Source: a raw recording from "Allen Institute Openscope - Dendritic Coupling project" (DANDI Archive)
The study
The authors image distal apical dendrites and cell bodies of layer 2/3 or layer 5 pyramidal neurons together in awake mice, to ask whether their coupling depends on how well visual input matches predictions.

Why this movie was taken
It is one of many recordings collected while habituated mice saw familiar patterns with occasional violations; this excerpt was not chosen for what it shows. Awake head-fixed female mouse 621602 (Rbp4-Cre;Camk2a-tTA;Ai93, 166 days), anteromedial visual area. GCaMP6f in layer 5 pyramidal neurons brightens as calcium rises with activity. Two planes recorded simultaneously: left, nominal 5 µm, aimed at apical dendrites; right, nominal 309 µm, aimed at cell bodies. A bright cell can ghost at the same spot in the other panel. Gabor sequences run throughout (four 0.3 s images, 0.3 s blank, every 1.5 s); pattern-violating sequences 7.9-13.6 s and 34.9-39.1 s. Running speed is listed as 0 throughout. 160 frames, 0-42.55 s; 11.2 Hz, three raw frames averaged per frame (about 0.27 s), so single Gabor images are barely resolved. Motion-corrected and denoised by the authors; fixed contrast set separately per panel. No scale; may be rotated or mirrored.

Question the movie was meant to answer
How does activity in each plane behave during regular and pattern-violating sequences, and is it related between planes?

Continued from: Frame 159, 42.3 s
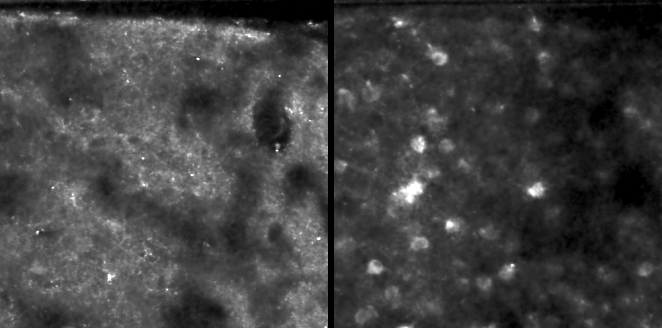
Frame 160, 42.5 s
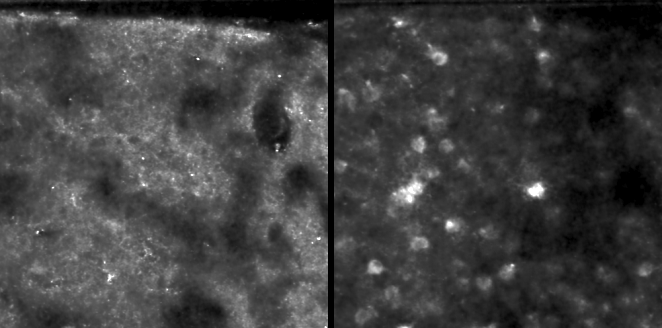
The near-synchronous layer 5 event splits apart within one frame, so its members did not share one firing pattern. The clustered somata already dim slightly and their separate bodies become easier to see, as expected when spiking slows and GCaMP6f begins to clear. The soma several cell widths away instead brightens further until its signal clips the display. It probably kept spiking, so my "compact burst" reading at 42.3 s is less secure for this cell, although a burst starting late in the previous averaged frame could look similar. A smaller soma farther off also brightens modestly, while the mid-field soma continues its decline. These opposite changes among otherwise steady neighbours argue against a focus shift, but shared input at onset remains possible.

Near the surface, the short process stays lit and a punctum appears close by, perhaps the same axon or tuft branch. Neither has a bright matching soma, so coupling remains unresolved as the recording ends.

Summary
Layer 5 pyramidal neurons combine input near their deep somata with feedback reaching apical tufts near the surface. In other work, tuft calcium spikes promote somatic bursting, and somatic spikes can invade the tuft. Here GCaMP6f shows sparse somatic activity, mostly passing from cell to cell, with occasional small groups. Large single-cell events peaked around 6.4 and 7.8 s, before the violations at 7.9 s. About eight somata brightened together at 12.0-12.6 s, then cleared at different rates, and another soma fired strongly at 13.6 s. Somata were nearly quiet from 21.9 to 27.3 s. One neuron began rising by 32.4 s, dipped at 34.0 s, reached the display limit at 34.8-36.1 s and fell by 36.9 s, probably through repeated bursting. Small groups became active together again at 40.9 s and 42.3-42.5 s, during regular sequences. Near the surface, thin processes and puncta flashed in distinct sets at 2.9, 12.0-12.6, 13.4-13.9, 17.1-18.5, 20.1, 26.0-26.5 and 37.5-39.3 s, probably in tuft branches or layer 5 axons.

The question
Partly for each plane's activity; only weakly for their relation. Deep somata fired sparsely in both conditions. The widest somatic event (12.3 s) and the widest surface event (39.1-39.3 s) fell within violations, and both, like the soma at 13.6 s, followed the likely altered fourth image by about half a second or less. But the other four violating sequences drew nothing comparable, group firing also occurred at 40.9 and 42.3 s without violations, and the large responses at 7.8 and 36.1 s began before their blocks. Seven violating sequences are too few to call this a surprise response. Between planes, more surface sites tended to be active when more somata were, even away from ghost positions (r about 0.44). Arousal, shared input or slight movement could produce that. The closest single match is at 13.6 s, when converging surface processes and one soma flashed together, with a faint partial repeat at 30.5 s. Soma-shaped surface patches were probably mostly ghosts, and no process was traced to a soma, so coupling within one neuron is not shown.

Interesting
First, one scattered set of surface branches lit together at 17.7-18.5 s and again at 26.0-26.5 s, without a soma that fired both times. One tuft or axon with an unseen parent could explain this, as branches of a V1 layer 5 tuft usually rise together (PMC6974354). I am confident of the recurrence, not of its source. Reconstructing the branches in a volume would test it.

Second, one soma stayed active from about 32.4 to 36.4 s, far longer than most. This could be intrinsic bursting or persistent input. I am confident of the prolonged calcium signal, less so of bursting. Targeted electrophysiology during imaging would test it.

Third, the process-bearing cell's process flared with little somatic signal at 2.1, 2.9 and 40.1 s, while the soma fired near 32 s without it. Local dendritic spikes or an overlying process of another cell could explain this. Confidence in the dissociation is high, in its cause low. Fast volumetric imaging of sparsely labelled cells would help.

Fourth, groups of somata rose together at 12.3, 40.9 and 42.3 s, then diverged. Shared input or arousal is possible, and stationary running does not exclude arousal. Pupil tracking and shuffled-timing tests across the session would separate coordination from chance.

